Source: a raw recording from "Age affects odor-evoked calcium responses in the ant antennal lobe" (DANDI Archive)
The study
The authors image odour responses in the antennal lobes of living clonal raider ant workers (Ooceraea biroi), nurse-like (about two weeks old) or forager-like (about two months old), to ask whether odour coding differs with age. Ants received five general odorants, two alarm pheromones or paraffin oil solvent; odours were at 3% or 48%.

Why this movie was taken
It is one recording of many, not chosen for what it shows, and may be uneventful. A 60-day-old ant is given 48% 4-methyl-3-heptanol (alarm pheromone), triggered from 2.4 to 7.4 s. GCaMP6s in Orco-positive olfactory sensory neurons reports calcium in their axons in the glomeruli. Right lobe, nominally lateral up and anterior right, but the picture may be rotated or mirrored. Two-photon; 40 volumes, 1.21 s apart, 0 to 47.18 s; 0.385 µm per pixel. Top row: mean of 4 planes 25-70 µm deep; bottom: mean of 4 planes 85-130 µm deep; glomeruli elsewhere are missed. Left: fluorescence, contrast set separately per row. Right: smoothed dF/F against the first 3 volumes (dark grey no change, brighter a rise, darker a fall). Planes are aligned in x and y only; depth shifts can cause flicker or mottling, and bleaching slow dimming.

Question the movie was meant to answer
Does calcium in the imaged glomeruli change around the odour pulse in this older ant and, if so, where, when and in which direction?

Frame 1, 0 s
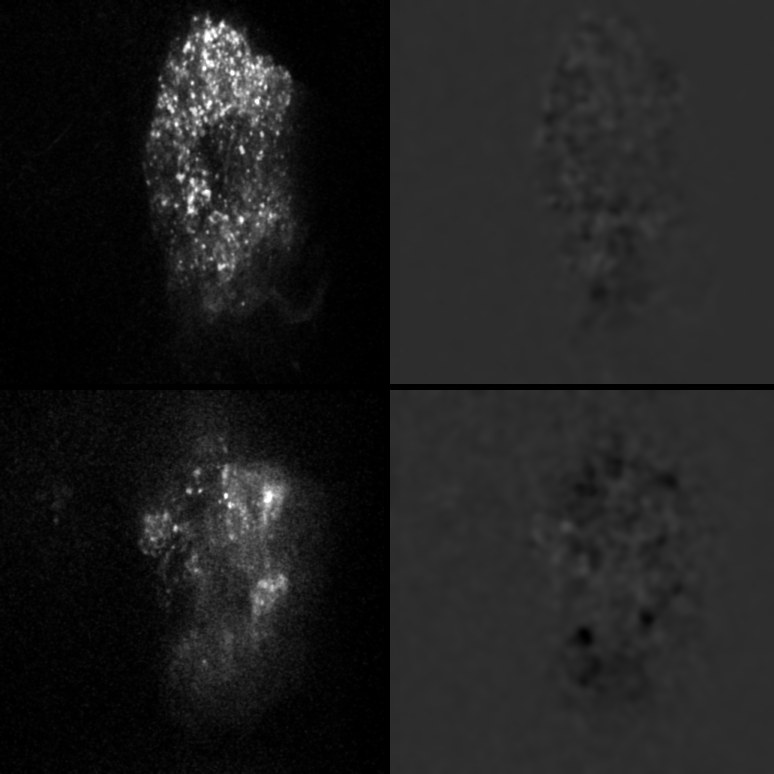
The antennal lobe is at rest, about two seconds before the alarm pheromone is triggered. Olfactory sensory neurons in the antenna send their axons here. In insects generally, neurons with the same receptor converge on shared glomeruli, where they synapse onto projection neurons and local interneurons. In ants, this receptor family is greatly expanded, giving hundreds of glomeruli. Odorant receptors work with Orco as cation channels, so odour binding depolarises the neuron, spikes reach the terminals and calcium enters. GCaMP6s reports that presynaptic calcium, not the output of the projection neurons.

Resting GCaMP6s already outlines the axons: the shallow planes hold dense bright puncta, probably varicosities or clustered terminals, around a dimmer core, whereas the deeper planes show a few compact, glomerulus-like clusters in a hazier neuropil. Resting brightness reflects expression and axon density as well as calcium, so it does not rank activity.

The dF/F is near zero with fine mottling. Two small low spots toward the nominally medial end of the deep planes mean less signal there than in the three-volume baseline that includes this one, through spontaneous fluctuation or a slight depth shift. The test is whether 4-methyl-3-heptanol now recruits particular glomeruli in this forager-aged ant, and for how long.

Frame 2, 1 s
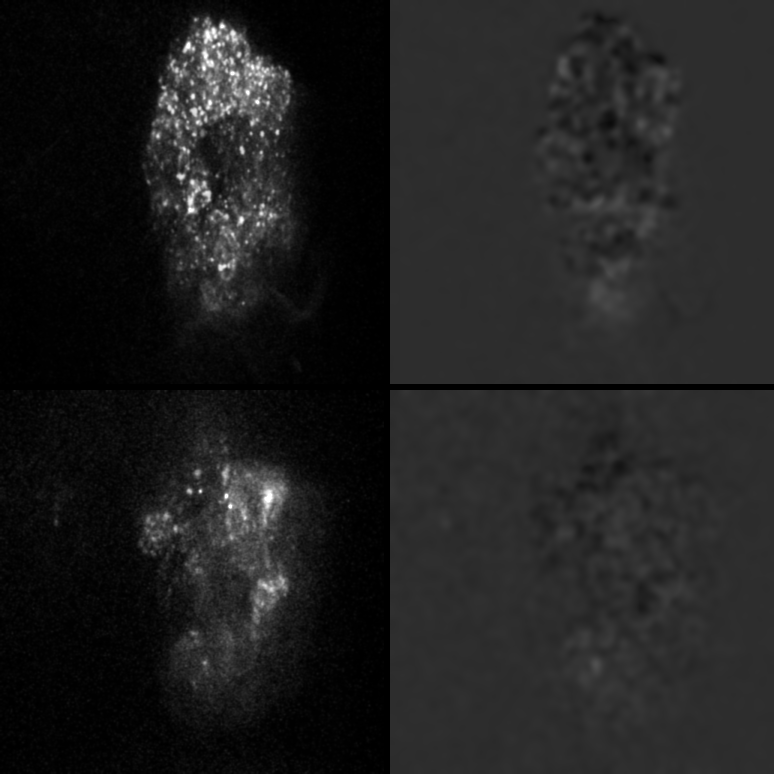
The lobe is still waiting for odour, about a second before the trigger, so this interval shows how much the resting signal wanders on its own. The two low spots at depth have largely faded, and the medial end now sits slightly above baseline in both depth ranges, while mixed small dips spread through the shallow lateral and central axons.

Spontaneous receptor-neuron spiking could move presynaptic calcium this much, but a slight depth shift is more likely. Rounded, glomerulus-like outlines have become clearer at the medial end in both depth ranges, as if the planes now cut different terminals, and rises and dips lie side by side. Because this volume is also part of the baseline, a low value in one volume forces higher values in the others. A convincing pheromone response should therefore exceed this mottling, fill a glomerulus-sized patch and last several volumes.

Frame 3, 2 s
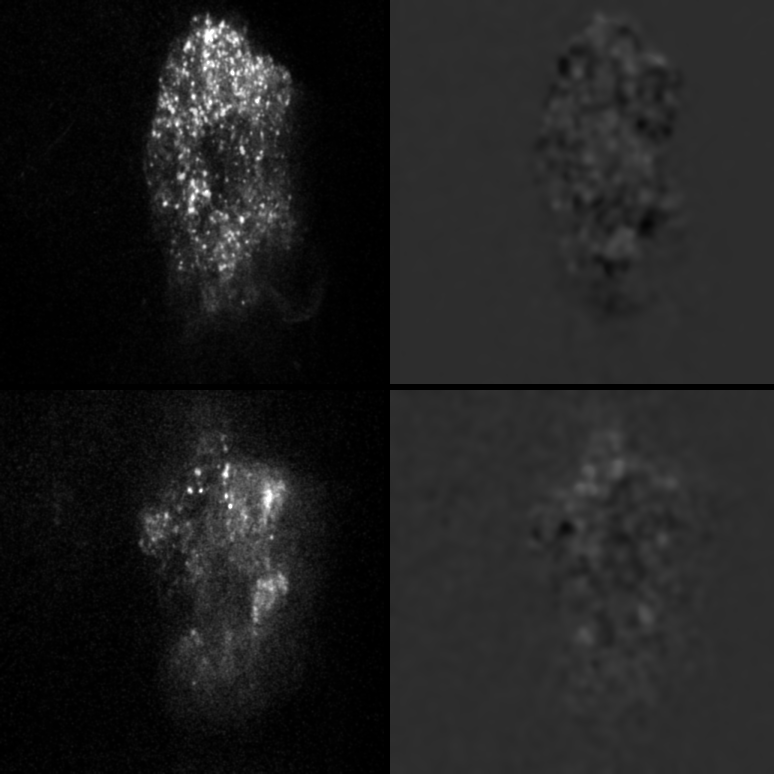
The receptor axons show no convincing pheromone response yet. This volume falls at the trigger, and odour must still travel to the antenna, enter the sensilla and open Orco channels before spikes load the terminals with calcium.

The pattern has largely swapped sign instead. The deep lateral terminals, below baseline a second ago, are slightly above it, while the shallow medial end has gone from a faint rise to a faint dip. One small shallow patch toward the medial end is raised, but dips border it, and the ring-like outlines there have broken up into puncta. That fits the planes cutting different terminals better than one glomerulus activating, although spontaneous firing could contribute.

Because this is the last of the three baseline volumes, opposing deviations are partly built in. If any odour-evoked calcium began within this volume, it would raise the baseline and make later responses look slightly smaller. The following volumes are the first independent test.

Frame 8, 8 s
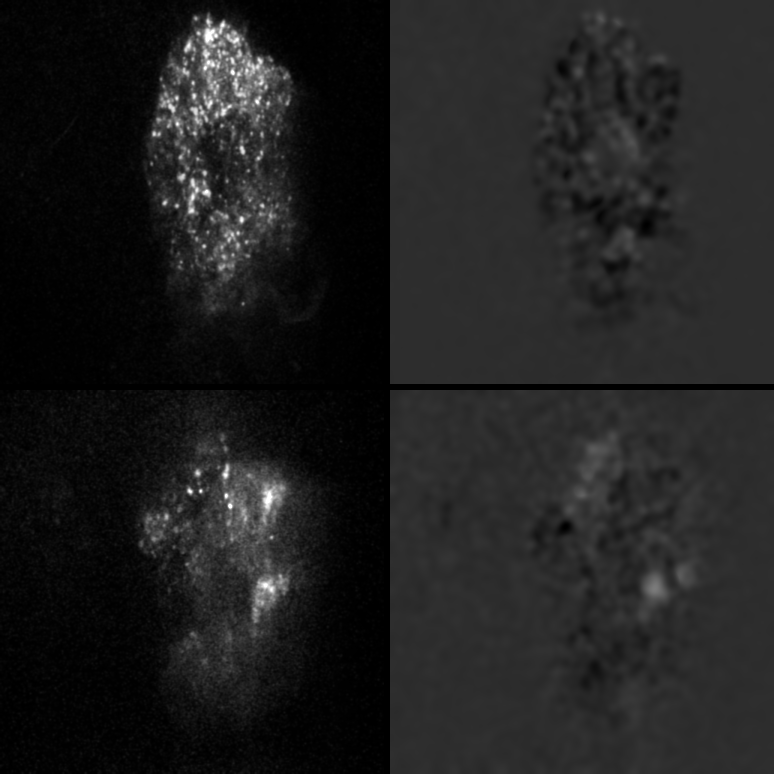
Receptor-neuron terminals in one deep, compact cluster on the nominally anterior side are probably now loading with calcium in response to the alarm pheromone. Their GCaMP6s signal, flat until 5 s, turns upward at 6-7 s while the odour is still on, and by 8 s fluorescence stands about 40% above rest in the core of a glomerulus-sized patch. A smaller neighbour starts slightly later. It looks weaker in the change map because its terminals are dim at rest, yet its own proportional rise is already similar. Few others join, so recruitment in the imaged planes looks sparse. Two adjacent patches could be two glomeruli or parts of one.

The delay of more than 3 s could reflect odour travel and slow build-up at the sensilla. A faint focus on the cluster's medial side had been raised since 2 s, before odour could act, so that part is probably a depth offset. The deep medial end also rose at 5-6 s then dipped, so small shifts continue; persistence will help decide.

The deep lateral rise and the shallow mixture of dips and raised core and medial patch were already forming at 2 s, making drift or an offset baseline likelier there than odour-evoked excitation or suppression.

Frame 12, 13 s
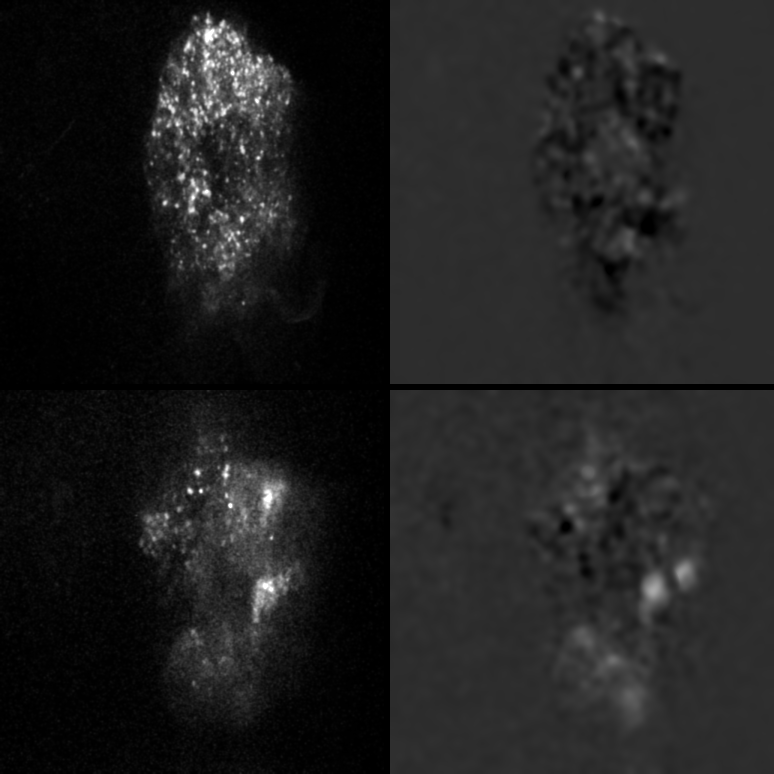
Receptor-neuron terminals in the deep anterior cluster still hold raised calcium more than 5 s after the trigger ended, which strengthens the case for a pheromone response. The main patch keeps growing, and its smaller neighbour nearly matches it in the change map by 10-11 s. Relative to its dim resting signal, the neighbour has by now risen more, roughly doubling against about 60% for the main core, so its faintness at 8 s need not mean weaker input. A strip near baseline still separates them, favouring two glomeruli, though two parts of one remain possible.

GCaMP6s decays slowly, but slow decay alone would not make the signal keep growing. Calcium entry therefore probably continues, perhaps because 4-methyl-3-heptanol lingers in the air or sensilla at this high concentration.

The shallow axons keep nearly the same pattern from 2 s to 13 s, so the lobe has held its depth closely while both patches grew, making depth shift a weaker explanation for them. The deep medial end behaves differently: it rises faintly at 10 s, dips at 11 s, then brightens at 12-13 s as rounded outlines reappear, so small shifts are likelier there than recruitment. A faint patch at its far tip stays above baseline from about 10 s but is too weak to call a response.

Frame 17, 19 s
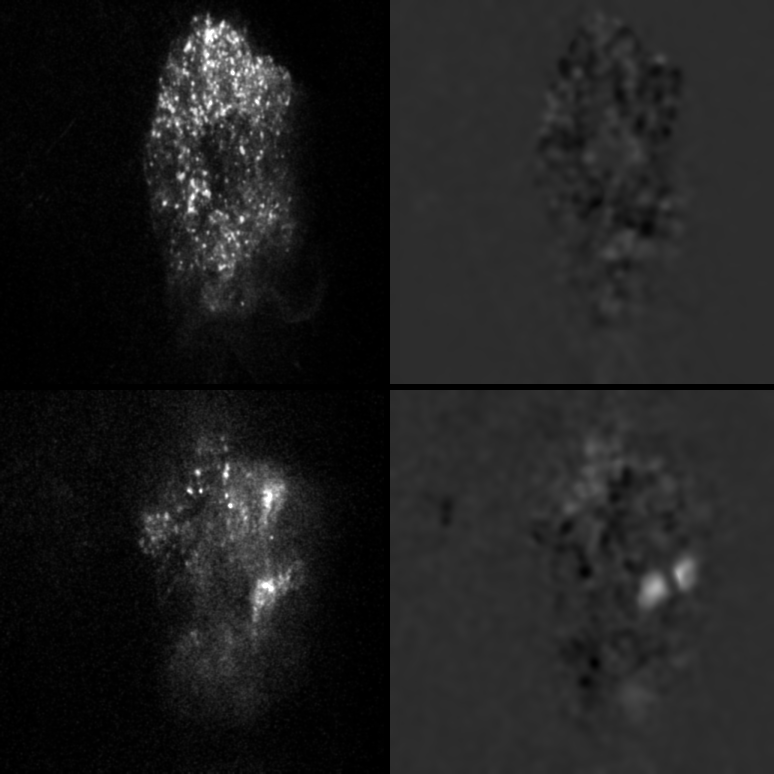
The receptor-neuron terminals in both deep anterior patches remain loaded with calcium about 12 s after the trigger ended. Growth has given way to a plateau: the main patch stays bright and its neighbour holds or gains slightly, with neither clearly decaying. GCaMP6s usually falls by half within a few seconds or less, so probe kinetics alone are unlikely to explain this. Lingering pheromone, or receptor neurons that keep firing after exposure, would sustain calcium entry; a lasting focus offset could still contribute, and the frames cannot separate these.

The medial end now gives stronger evidence of depth movement. Its deep part dips at 15 and 17 s, rises at 18 s and dips again at 19 s, while the shallow medial end is darkest at 13 and 18 s, when the deep part is bright. Such opposed flicker fits tissue moving through the planes. Both anterior patches persist through these swings, so the sustained response remains sparse, with no new glomerulus convincingly recruited.

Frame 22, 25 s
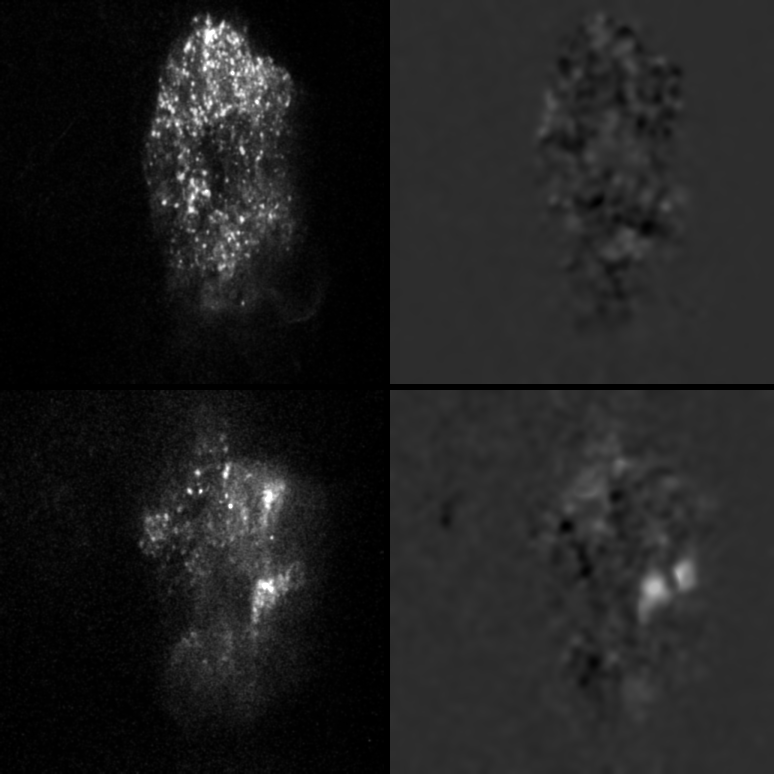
The receptor-neuron terminals in both deep anterior patches still hold high calcium about 18 s after the trigger ended, with no clear decay in either. Calcium entry probably continues, through lingering pheromone or prolonged receptor-neuron firing, although a lasting focus offset could still add to the signal.

The main patch again carries a short tail toward the medial side, clearest at 23-25 s. This is not new: terminals at that spot have read slightly above baseline since 2 s, and the tail was visible at 7 s and at 12-18 s before fading briefly at 19 s. It could be neighbouring terminals or incoming axons of the same receptor-neuron group. Because the offset preceded the odour's effect and comes and goes, small depth shifts are the likelier cause, and it is not evidence for spreading recruitment.

The shallow medial end darkens at 22-24 s and partly recovers, while the deep medial end is least dark at 22-23 s and dips again by 24 s. This again fits tissue movement better than inhibition, although the opposition is imperfect. The faint patch at the far deep medial end persists but stays too weak to call a response.

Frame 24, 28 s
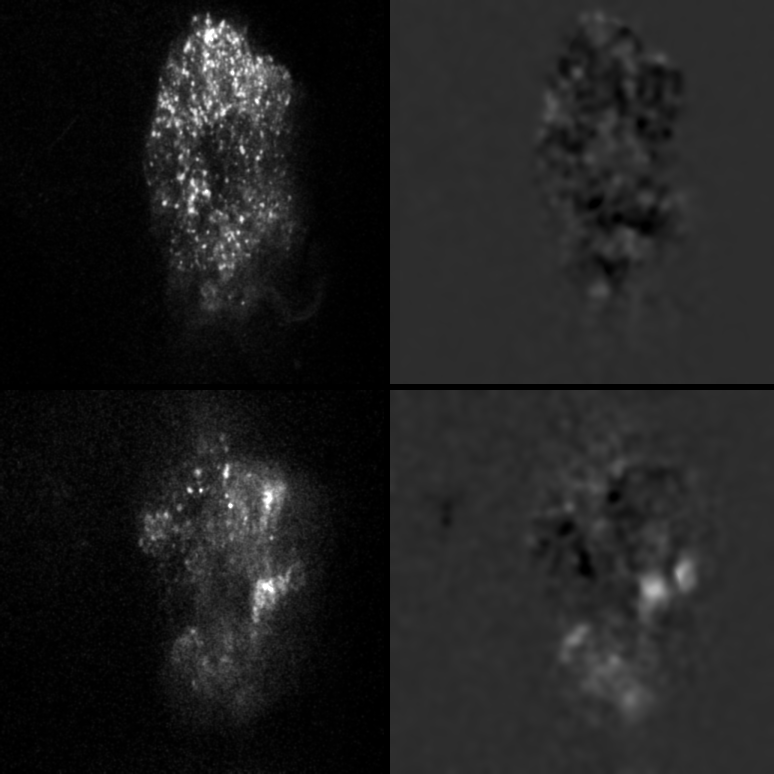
The receptor-neuron terminals in both deep anterior patches still hold raised calcium about 20 s after the trigger ended, but the plateau may be starting to ease. At 28 s the main patch looks slightly more compact and its neighbour a little dimmer. One volume is too little to call decay, since a depth shift happens at the same time.

That shift shows at the deep medial end, which goes from a dip at 25 s to a broad rise at 27-28 s as rounded, glomerulus-like outlines reappear. Late recruitment by lingering pheromone is possible, but this region has flickered the same way since before the odour, so the planes are more likely cutting different terminals. Meanwhile the shallow axons darken widely while a small outlined patch at their far medial end brightens, and the deep lateral rise fades.

The main patch's medial tail rounds off at 27 s and weakens by 28 s, which further weakens the case for spreading recruitment.

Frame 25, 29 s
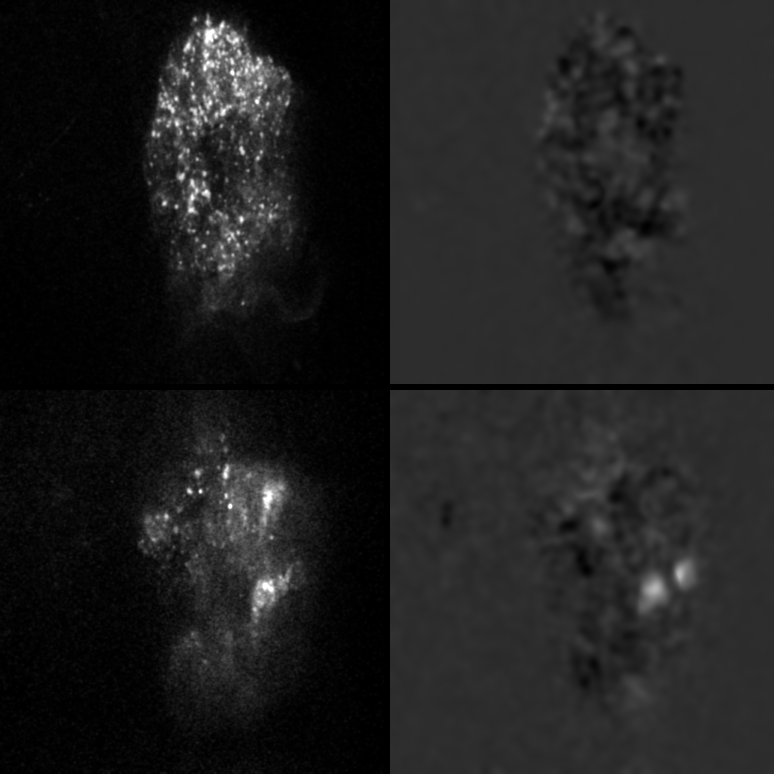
The receptor-neuron terminals in both deep anterior patches still hold high calcium about 22 s after the trigger ended. The neighbour matches its 28 s level, while the main patch loses a little more of its average rise even though its core barely changes. That could be the first slow clearance of calcium, or a slight depth shift trimming the patch's edge; either way the fall is far slower than GCaMP6s itself decays, so calcium entry probably continues.

The deep medial end falls from its broad rise to near or below baseline within one 1.2 s volume, and its rounded outlines blur. GCaMP6s would be unlikely to clear a real calcium rise that completely so fast, so this argues against late recruitment there. The small outlined patch at the shallow far medial end vanishes in the same step, as expected if tissue moved through both sets of planes.

The main patch's medial tail stays weak through that step, so activity is not spreading that way. A faint new spot in the deep centre borders dips and is no larger than earlier flicker.

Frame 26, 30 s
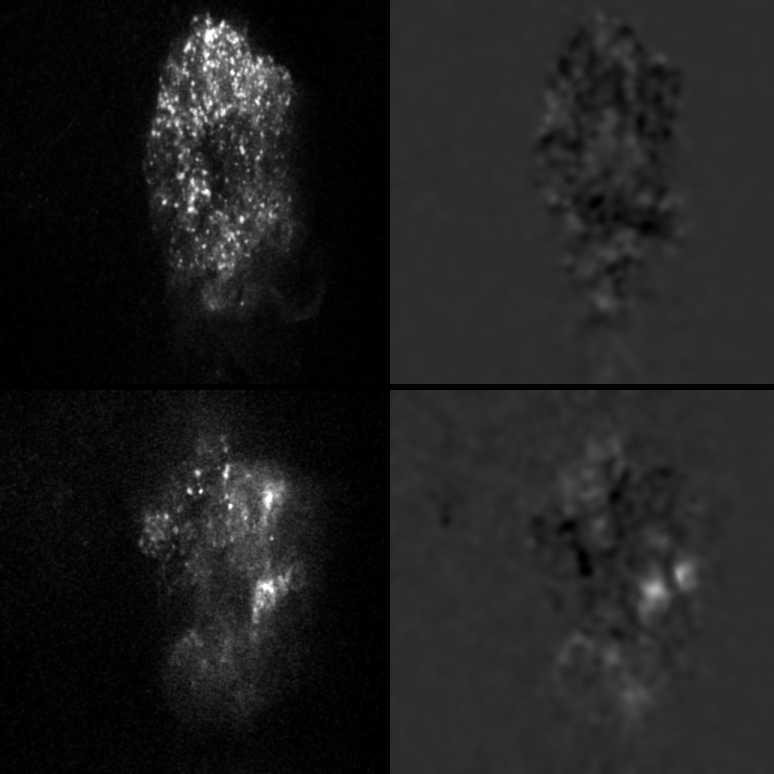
The receptor-neuron terminals in both deep anterior patches remain loaded with calcium about 23 s after the trigger ended. The main patch's core is about as bright as a volume ago, but its average rise has eased by about a fifth since 27 s and the neighbour's by about a quarter. Slow clearance may be starting. Because the loss is mostly outside the main core and the lobe keeps moving, a slight focus change could do the same, and calcium entry probably continues.

The deep medial end swings back above baseline in one volume, this time as a thin ring around a near-baseline centre, with fainter patches beside it. In honeybees, receptor axons end mainly in a glomerulus's outer rim, so a ring alone would not exclude activation. But similar outlines came and went at 27-29 s, and a rounded outline returns at the shallow medial end in the same step, so depth movement is likelier. Because both depths rise together here, the opposed flicker stressed at 19 s is not a consistent rule.

The faint deep central spot weakens, as expected of flicker.

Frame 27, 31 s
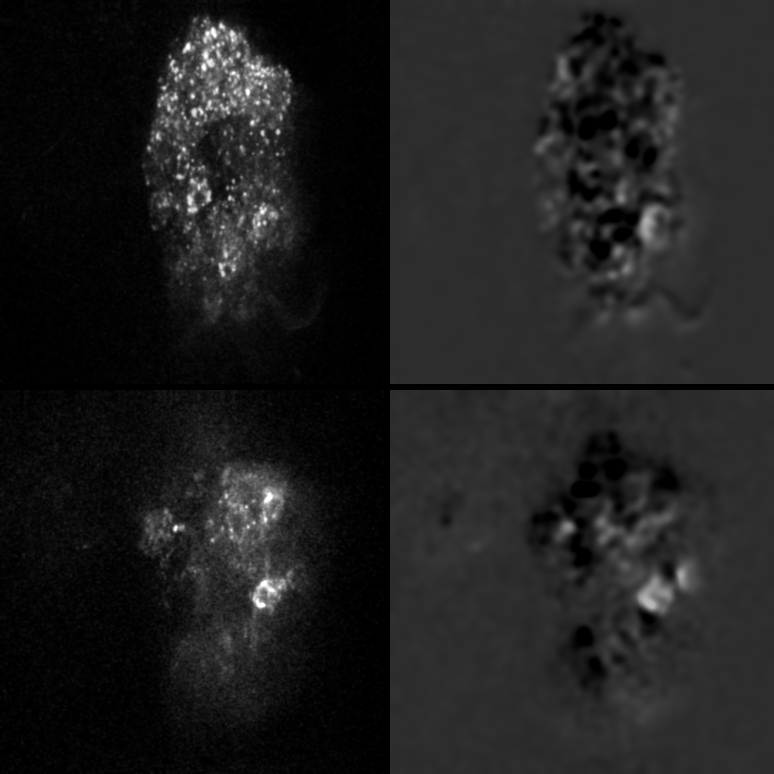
The antennal lobe probably moves in depth here, more than in any earlier step, so these axon changes say little about calcium. Within one volume, bright puncta disappear from the deep lateral end and the dim shallow core sharpens and widens. Strong dips spread through both depth ranges, too fast and too widespread for GCaMP6s decay or inhibition to be likely. The planes may now cut deeper tissue, since the lost puncta resemble those above.

The deep main cluster stays bright but now appears as a ring of terminals around a dimmer centre, consistent with a cut through a glomerulus whose receptor axons fill its rim. Its neighbour weakens, with new dips beside both. As the baseline came from a different cut, neither change measures the response.

A glomerulus-sized patch appears in the shallow planes roughly above the main cluster. It could be an upper part of the same glomerulus or another one, but its arrival with the shift argues against late recruitment.

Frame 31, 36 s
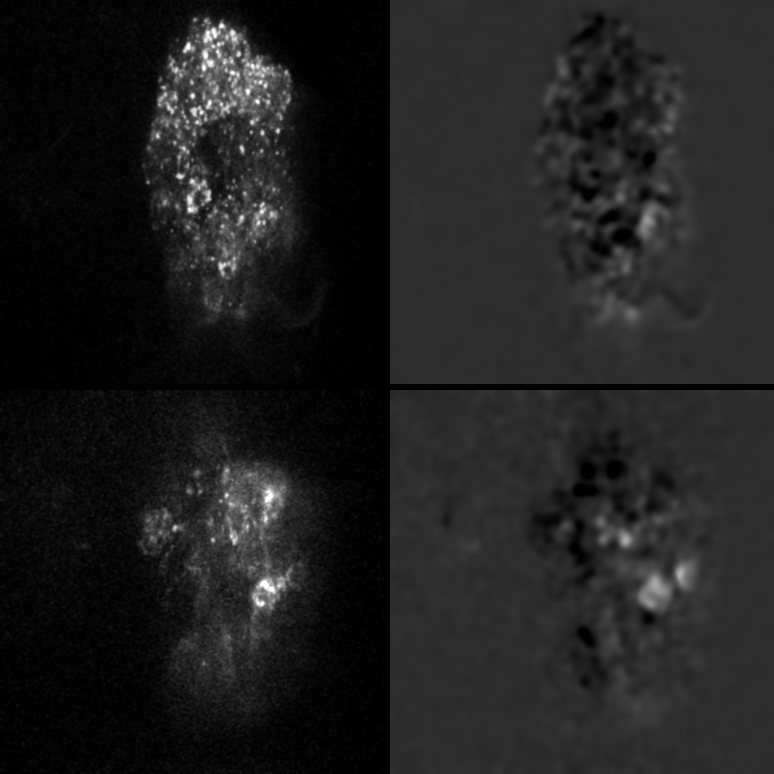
The antennal lobe stays displaced in depth through about 35 s, then moves partly back toward its earlier position at 36 s. Small deep lateral puncta reappear, and the strong dips ease at both depths in one volume, so those dips came mainly from displaced tissue rather than from inhibition of the receptor neurons.

The terminals in both deep anterior patches still read above baseline about 29 s after the trigger ended. The neighbour regains brightness as the tissue moves back, so its weakening at 31 s was probably optical. The main patch stays bright in both positions, favouring lasting calcium entry, though an offset from baseline remains. It looks slightly dimmer and less ring-like at 36 s, but the simultaneous movement prevents reading this as decay.

The shallow anterior patch holds while the tissue is displaced and fades with its return, further weakening late recruitment. A small deep central spot, which appeared with the displacement at 31 s, has brightened in every volume since, even while the depth hardly changed from 31 to 34 s. Local calcium in one axon or varicosity is therefore possible, but the spot is too small, and too late after the odour, to call a glomerular response.

